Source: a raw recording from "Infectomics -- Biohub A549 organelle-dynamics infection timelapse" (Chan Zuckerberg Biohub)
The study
The archive films live human A549 lung adenocarcinoma cells carrying fluorescent reporters, on a combined label-free and light-sheet microscope, with or without flavivirus. With this marker there are 45 Zika fields (MOI 5, five wells) and 9 uninfected fields (one well).

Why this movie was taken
It is one field of many, from Zika well A4, not chosen for what it shows; it may be uneventful. Left: light-sheet fluorescence, green = SEC61B (endoplasmic reticulum), magenta = pAL17 (viral infection reporter). From general knowledge, not the record, such sensors are anchored in the ER and move to the nucleus when cut by the viral protease. Right: label-free phase of the same field, one plane. 0.260 µm per pixel; 57 frames, 30 min apart, from 5 to 33 h after infection (taking the archive's 'hours post perturbation' as the first frame). Nine frames are empty and shown black. Fluorescence is a projection that may not span the full cell depth, shown at gamma 0.7 with fixed contrast; the brightest parts can saturate. Bleaching, drift and focus are uncorrected. Fields of one well can overlap and are not independent replicates.

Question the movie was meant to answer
Over this period, do the ER marker, the reporter's intensity and location, and cell shape and number change, and if so, when and in which cells?

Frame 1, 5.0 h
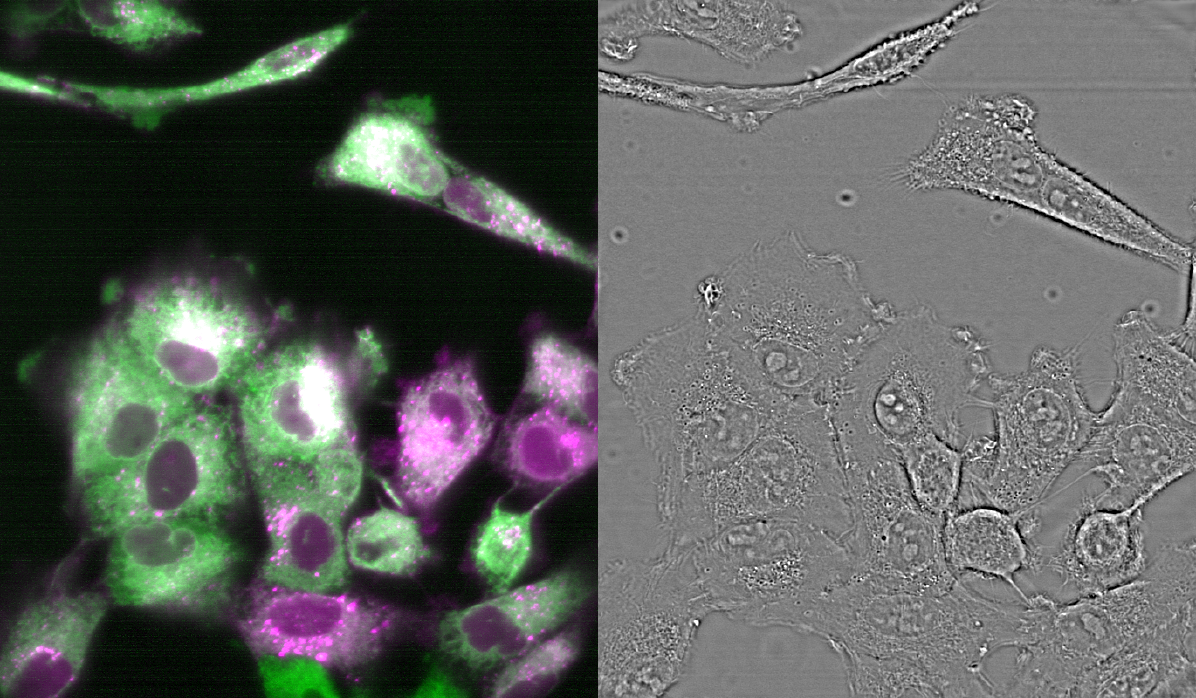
These A549 lung epithelial cells carry SEC61B, a subunit of the translocon through which new proteins enter the ER, so it traces the ER network and the nuclear envelope continuous with it. Zika virus depends on this organelle: its polyprotein is made at ER membranes, cut partly by the viral NS2B-3 protease, and its RNA is copied in remodelled ER. If pAL17 works like similar sensors, protease cleavage would free its fluorescent part to enter the nucleus. The movie can therefore test whether ER reorganisation, reporter relocation and cell damage follow one another in the same cells.

At 5 h most cells are spread and attached, with lamellae, intact nuclei and clear nucleoli in phase; a few are small and rounded. In most, SEC61B fills the cytoplasm and rims the nucleus. Three cells already hold a dense juxtanuclear mass rich in both markers, and in two of the clustered cells the nucleus is flattened or indented against it. That could be early viral remodelling, but 5 h is early, and crowded ER or marker overexpression could look similar. Reporter levels vary widely, with cytoplasmic puncta of unknown identity. Several nuclei already contain reporter, so later cleavage must be judged as a nuclear rise within each cell.

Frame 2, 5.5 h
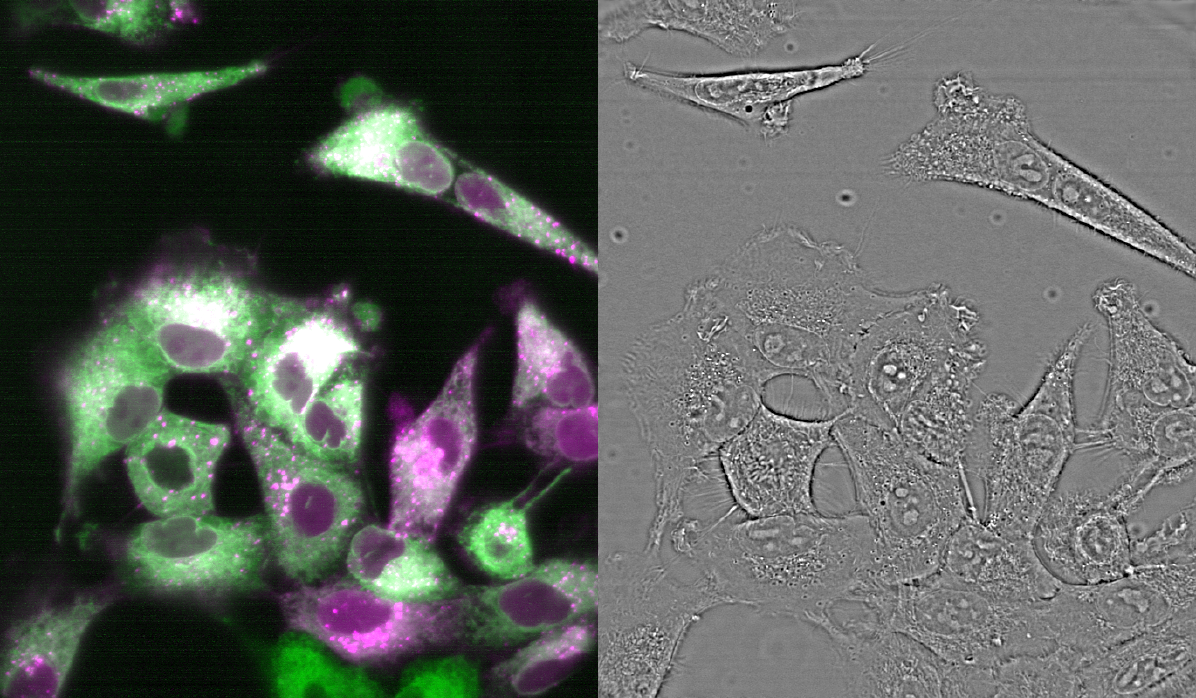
The cells are mainly remodelling their attachments, with no shared rise in nuclear pAL17. In the cluster, one broad, flat cell has pulled in its margins, opening gaps to its neighbours while thin corner tethers hold, so actomyosin contraction with partial loss of adhesion is likely. Its nucleus looks smaller and holds less reporter, the opposite of the expected cleavage signal. SEC61B still rims that nucleus, so the envelope has not visibly broken down; early mitotic rounding, stress or ordinary retraction all remain possible.

Elsewhere, the elongated cell above the cluster has shortened sharply, leaving fine fibres at one tip, as in tail release during migration. A rounded cell beside the cluster has flattened, and its ER now sits to one side of an indented nucleus. That such an arrangement becomes visible within 30 minutes of a shape change favours cell geometry and ER crowding as one cause of the juxtanuclear masses, and weakens their value as a sign of infection.

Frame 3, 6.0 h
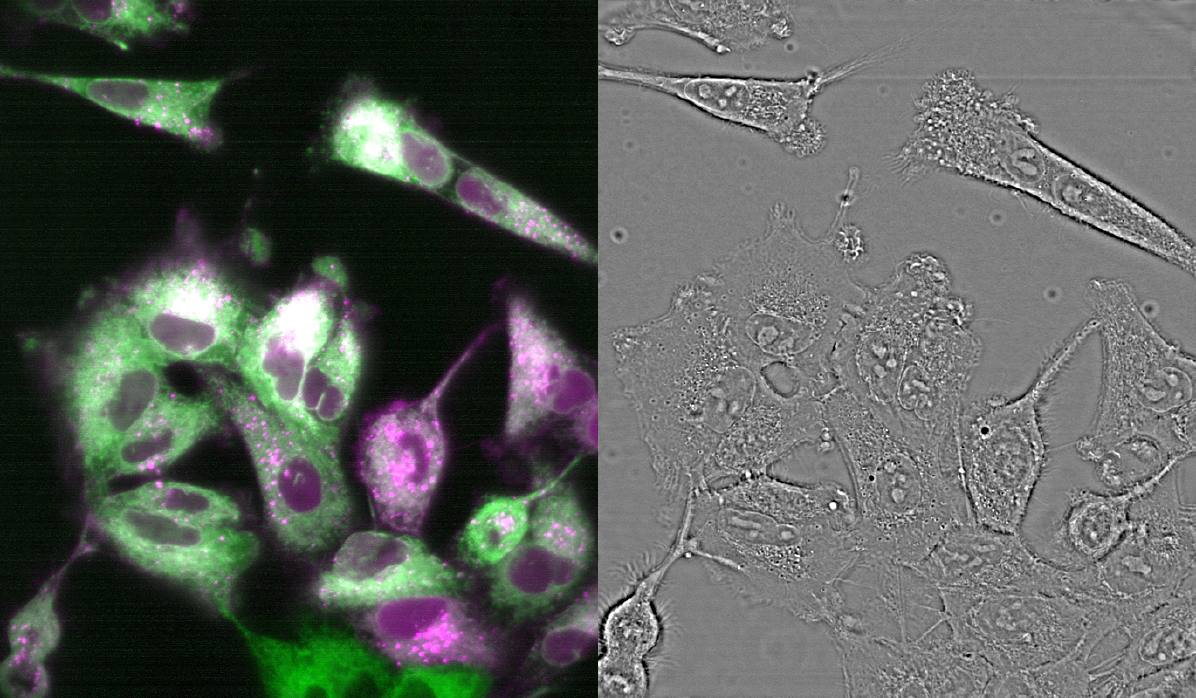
The cells are still moving and adjusting their adhesions, with no clear nuclear gain of pAL17. The clustered cell that contracted earlier has spread again, filling the gaps along its sides with an intact nucleus, so its contraction was probably a reversible retraction and mitotic rounding is now unlikely. The gap has shifted to the cell below it, whose upper margin has pulled back.

The reporter-rich spindle cell has drawn its body into a compact shape but keeps a long tether to its neighbour, as if contractility outpaced adhesion release. Its pAL17 stays in cytoplasmic puncta and its nucleus remains dimmer than the cytoplasm, so this rounding is not accompanied by the expected cleavage signal. At the lower left, another cell has narrowed sharply behind a similar tether.

One indented nucleus in the cluster now appears as two lobes separated by a SEC61B-lined cleft. A deepening envelope fold or a rotated view fits better than division, since no condensed chromosomes are seen.

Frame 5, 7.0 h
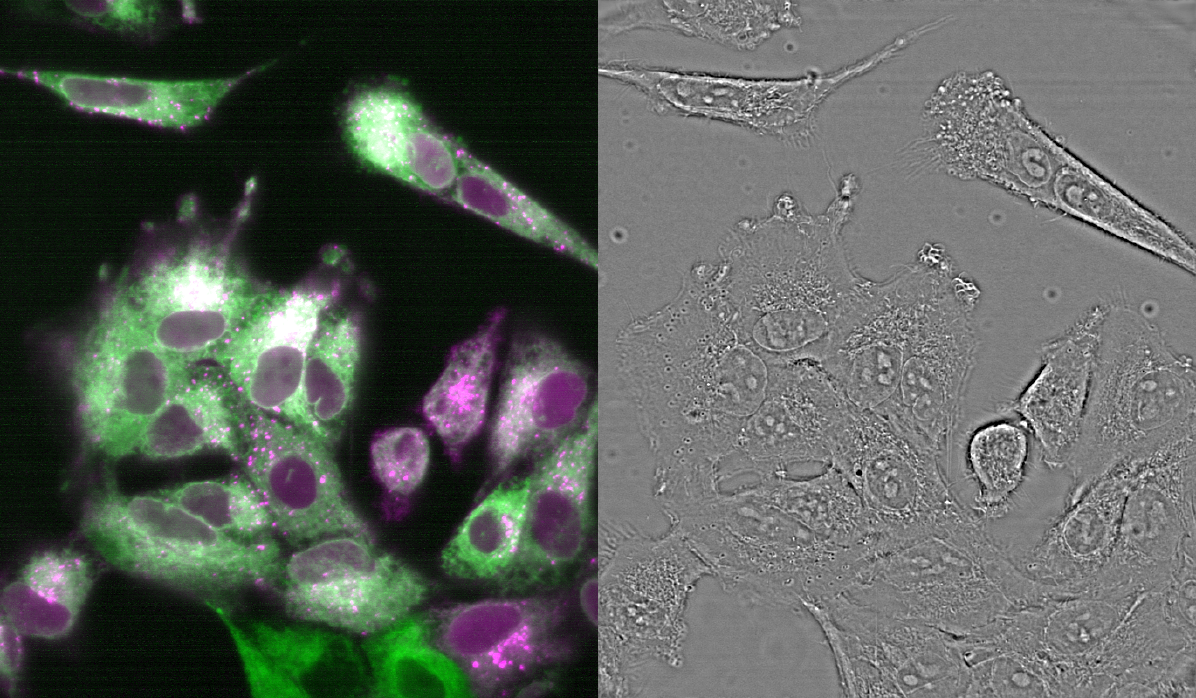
The reporter-rich spindle cell has given way to two neighbouring bodies, most likely daughters of a division. It first became nearly spherical and refractile on thin tethers; by 7 h a small rounded cell with an indented nucleus lies beside one that has spread along the old tether's path, as daughters often do along retraction fibres. If so, its earlier rounding was probably mitotic rather than simple excess contractility. No chromosome plate or furrow was captured, and the spread body shows no clear nucleus, so separation of two stacked cells or an anucleate fragment remains possible.

The small tethered cell near them and the narrowed lower-left cell have both spread again, so those contractions were reversible, not signs of damage. The two-lobed nucleus is now a single outline with a hooked, SEC61B-lined infold, supporting an envelope fold. No shared nuclear rise in pAL17 is evident; the lower-left cell's nucleus is reporter-rich, but its earlier narrow shape prevents comparison.

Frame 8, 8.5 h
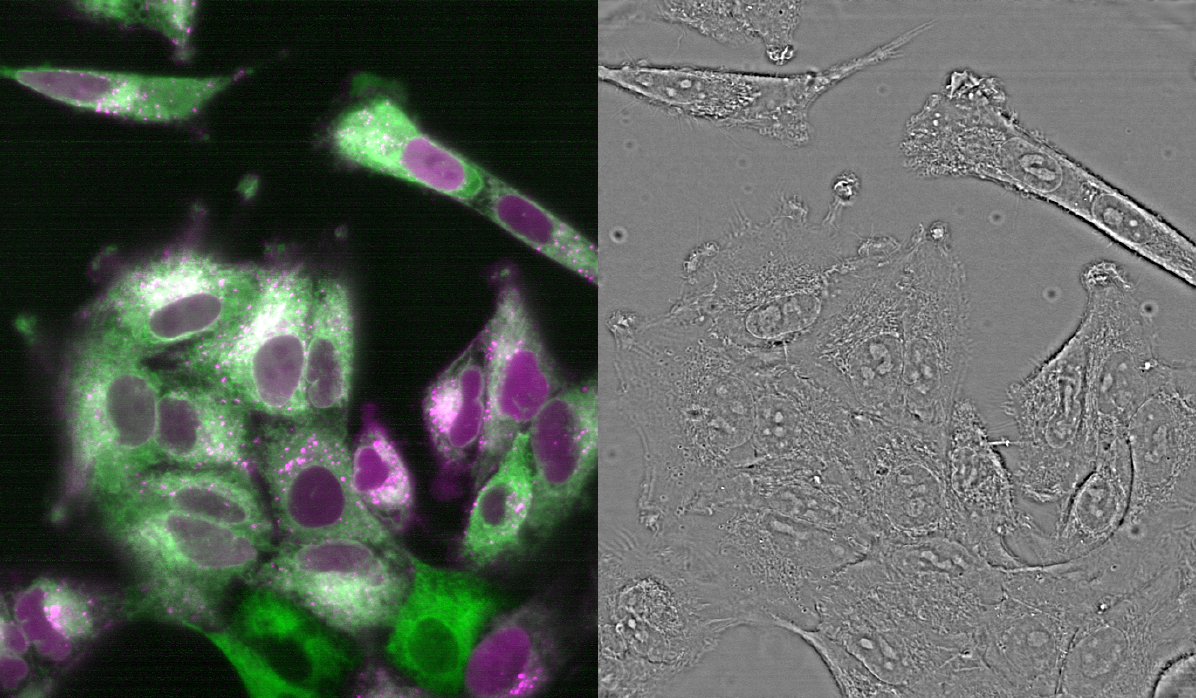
The two bodies from the reporter-rich spindle cell are now re-spreading as nucleated cells, which strengthens the case for division and rules out an anucleate fragment. By 7.5 h each has a distinct nucleus, and a thin strand, possibly a midbody remnant or retraction fibre, joins them through 8 h. The lower one then flattens and elongates against the cluster. Their nuclei are lobed or indented at 8.5 h, as often seen in early G1, though cell crowding could do the same.

pAL17 has entered both re-formed nuclei but has not yet built up there: at 8.5 h each holds roughly three quarters of the level in the dense cytoplasm beside it, much as in the parent. Daughters in an uninfected field also re-form nuclei no richer than their cytoplasm, so division alone does not concentrate the reporter. The undivided tip cell of the elongated pair is slightly ahead, its nucleus now about level with its cytoplasm. A related sensor begins nuclear entry about 8 h into dengue infection [PMC9640912], so this could be the first cleavage. Cluster nuclei stay dimmer than their cytoplasm. Their cells have closed the gap between them, with SEC61B rimming intact nuclei, so adhesion is recovering without visible ER collapse.

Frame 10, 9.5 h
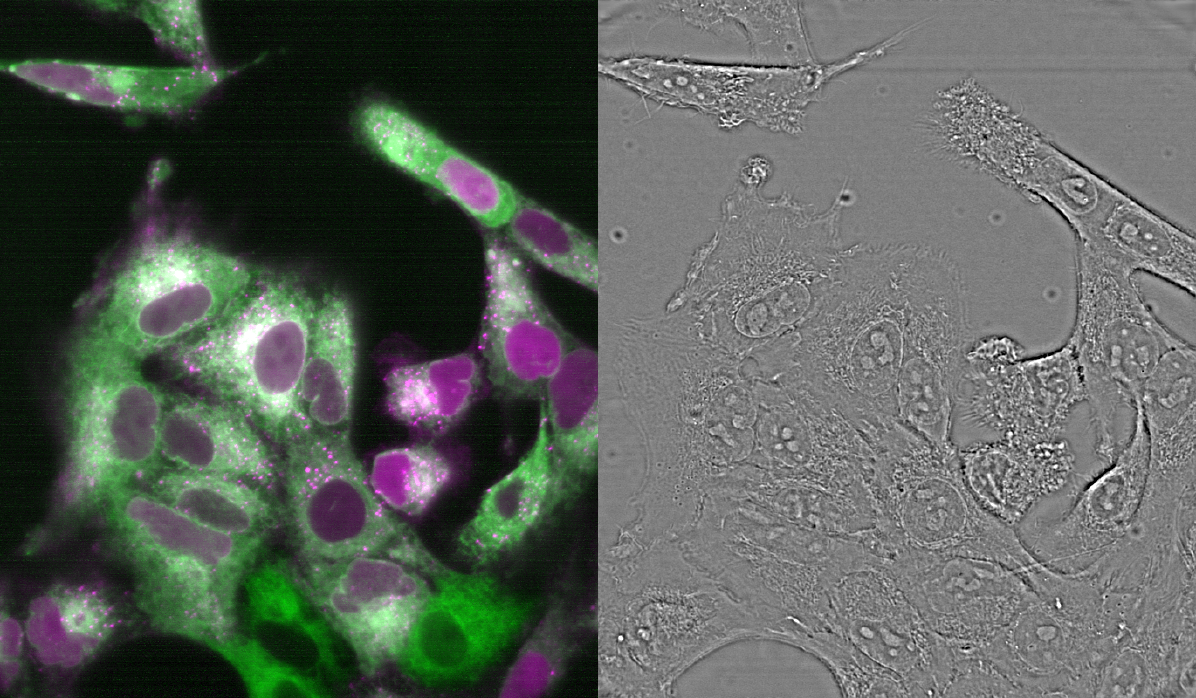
PAL17 begins to gather in nuclei, and it does so in undivided cells as well as in the two probable daughters. The tip cell of the elongated pair and the reporter-rich neighbour of the daughters both gain roughly a third in nuclear pAL17 since 8.5 h, and both nuclei now exceed their cytoplasm. Neither has divided or rounded, so release of soluble reporter by viral protease fits better than envelope re-formation. The daughters' nuclei rise from below to about equal with their cytoplasm. Most cluster nuclei remain dimmer than their cytoplasm, and the hooked infold persists in one of them, so it is a stable envelope fold.

The daughters settle into polarised interphase cells, shorter and broader, with ruffled margins carrying fine spikes, which fits actin-driven protrusion. In each, the SEC61B- and pAL17-rich mass sits to one side of the nucleus, flattening or notching it. It has kept close to the nucleus through these shape changes, so it may be organised around the centrosome and Golgi, though neither is labelled.

The reporter-rich neighbour has extended up to meet the elongated pair, whose broad front has narrowed, and a cell at the cluster's free edge pushes out a new ruffle. There is no sign of cytopathic damage.

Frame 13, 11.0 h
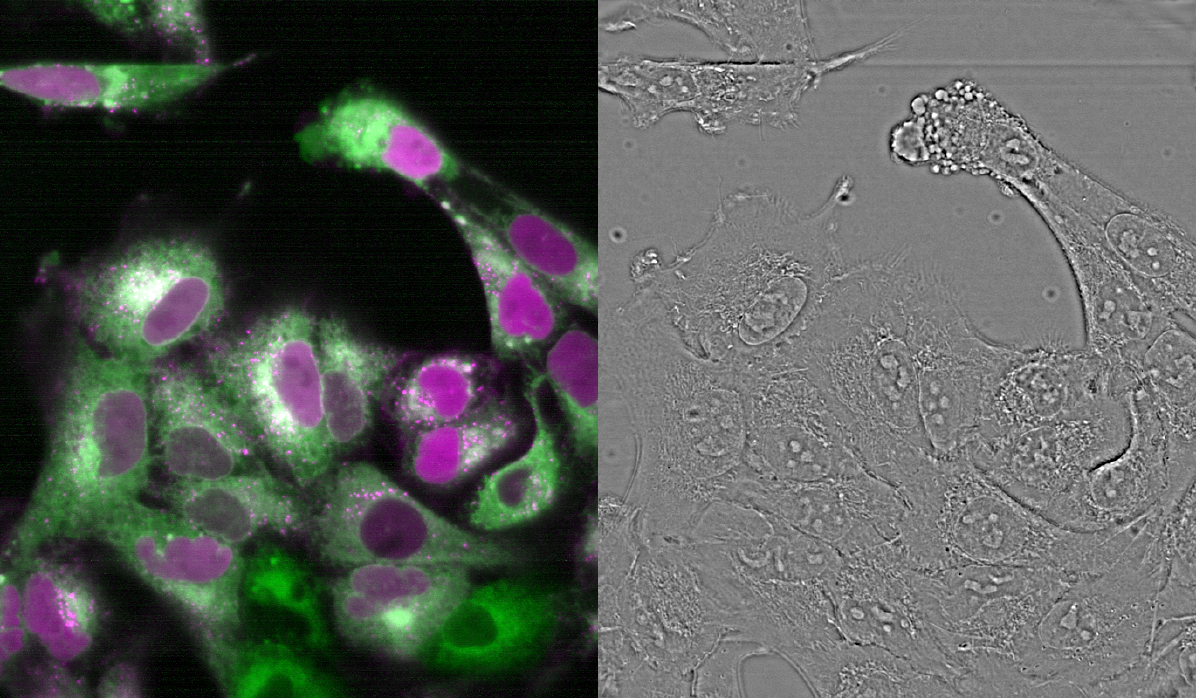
Nuclear pAL17 is now rising across much of the cluster, in cells that have not divided. At the left edge and in the lower lobed nucleus it has drawn level with or passed the cytoplasm, and the uppermost cell and the lower central cell are close behind. Other nuclei, including a large pale-cytoplasm cell in the lower cluster, stay clearly dimmer than their cytoplasm. A spreading but unsynchronised release of reporter by viral protease fits this best, since these nuclei have neither re-formed nor shrunk together.

The elongated cell at the free tip is contracting and blebbing. Its ruffled front retracts by 10 h around a SEC61B-containing lobe, and by 11 h many round blebs cover that end, as when actomyosin pressure tears membrane from the cortex. It has also drawn away from its partner, leaving thin strands. Its nucleus was filling with pAL17 before this contraction, so compaction is not the main cause; stress or early death remain possible.

In the uppermost cluster cell, ER has gathered around the nucleus while its thin lamella stays spread, so this is not whole-cell rounding. The probable daughters flatten against each other and the cluster, and their nuclei lose their clefts, supporting post-mitotic or crowding folds over lasting viral deformation.

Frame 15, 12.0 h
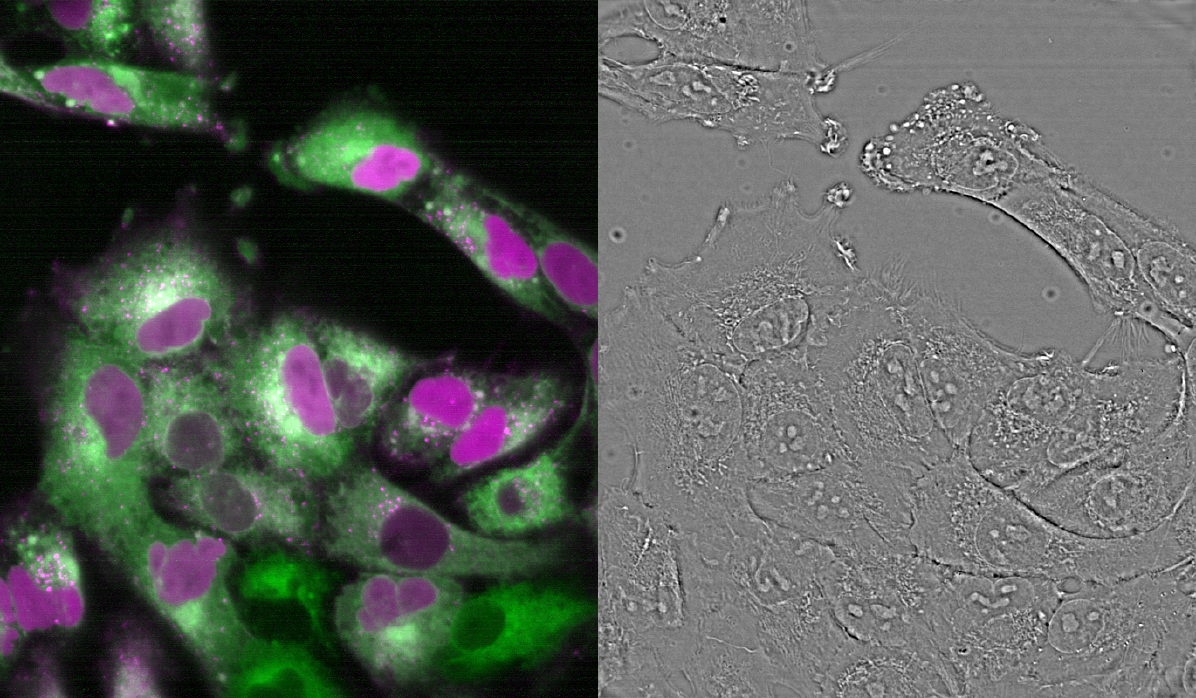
Within this hour pAL17 crosses into nuclei in much of the cluster: in the uppermost, right-hand and lower central cells the nucleus goes from dimmer to brighter than its cytoplasm. The left-edge and lower lobed nuclei stay ahead. A few cells lag, with nuclei still below their cytoplasm. Such staggered entry in undivided cells fits viral protease acting at different times in each.

The elongated tip cell is recovering from its contraction. Its large blebs shrink by 11.5 h, and by 12 h it has a broader front with only small blebs and ruffles, as when cortical actin re-forms beneath the membrane. Its intact nucleus and visible nucleolus argue against death or mitotic entry. Nuclear pAL17 stays high as the body re-spreads while its cytoplasm dims, which points to relocation rather than compaction.

The reporter-rich cell between the daughters and the elongated pair has let go of the daughters and moved up behind the tip cell, leaving fine retraction fibres across the widened gap. The uppermost cluster cell and the separate elongated cell extend ruffled fronts into the remaining space.

Several nuclei newly indent or lobe, including a dim one in the cluster, while a lower one shows deep, SEC61B-lined clefts. Because bright and dim nuclei both fold, folding does not track reporter gain; crowding and cell traction are plausible causes.

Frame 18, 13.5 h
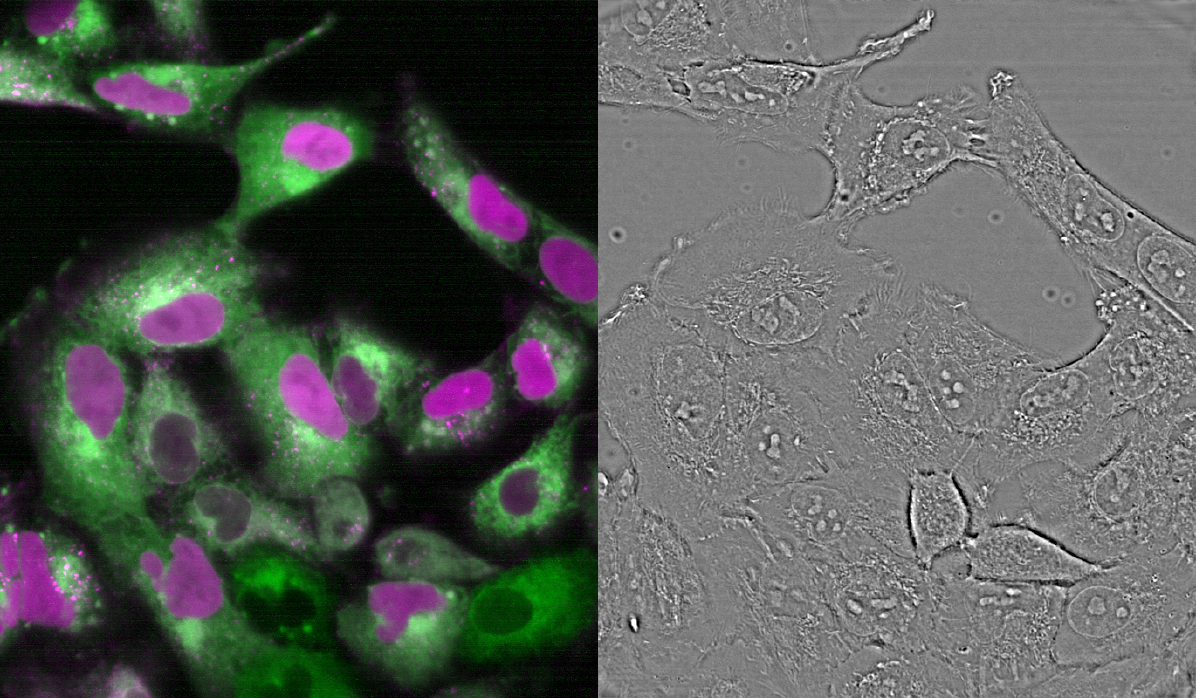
A dim-nucleus cell in the lower cluster has probably divided. It is still flat with an intact nucleus at 12.5 h, becomes a refractile body on a tail by 13 h, and is two compact neighbouring bodies by 13.5 h. At 13 h the nuclear outline is lost and SEC61B and pAL17 surround a small dark centre, which fits envelope breakdown with ER excluded from chromosomes, though no clear plate or furrow is seen. Neither body yet has a reporter-rich nucleus. Entry into division shows this cell was not arrested.

Elsewhere pAL17 continues to leave the cytoplasm for the nucleus in most reporter-bearing cells. In the right-hand and left-edge cluster cells the nucleus now holds about twice its cytoplasmic level, as the cytoplasmic puncta thin out. In the right-hand cell SEC61B also turns from a granular network into a smoother haze as its reporter shifts. Dim nuclei are now the minority, so the shift has become field-wide though not complete.

The former tip cell loses its blebs, leaves its partner and bridges to the uppermost cluster cell, so its recovery is complete, with its nucleus still pAL17-rich. The earlier daughters separate; one moves to the elongated pair with a blebbing edge.

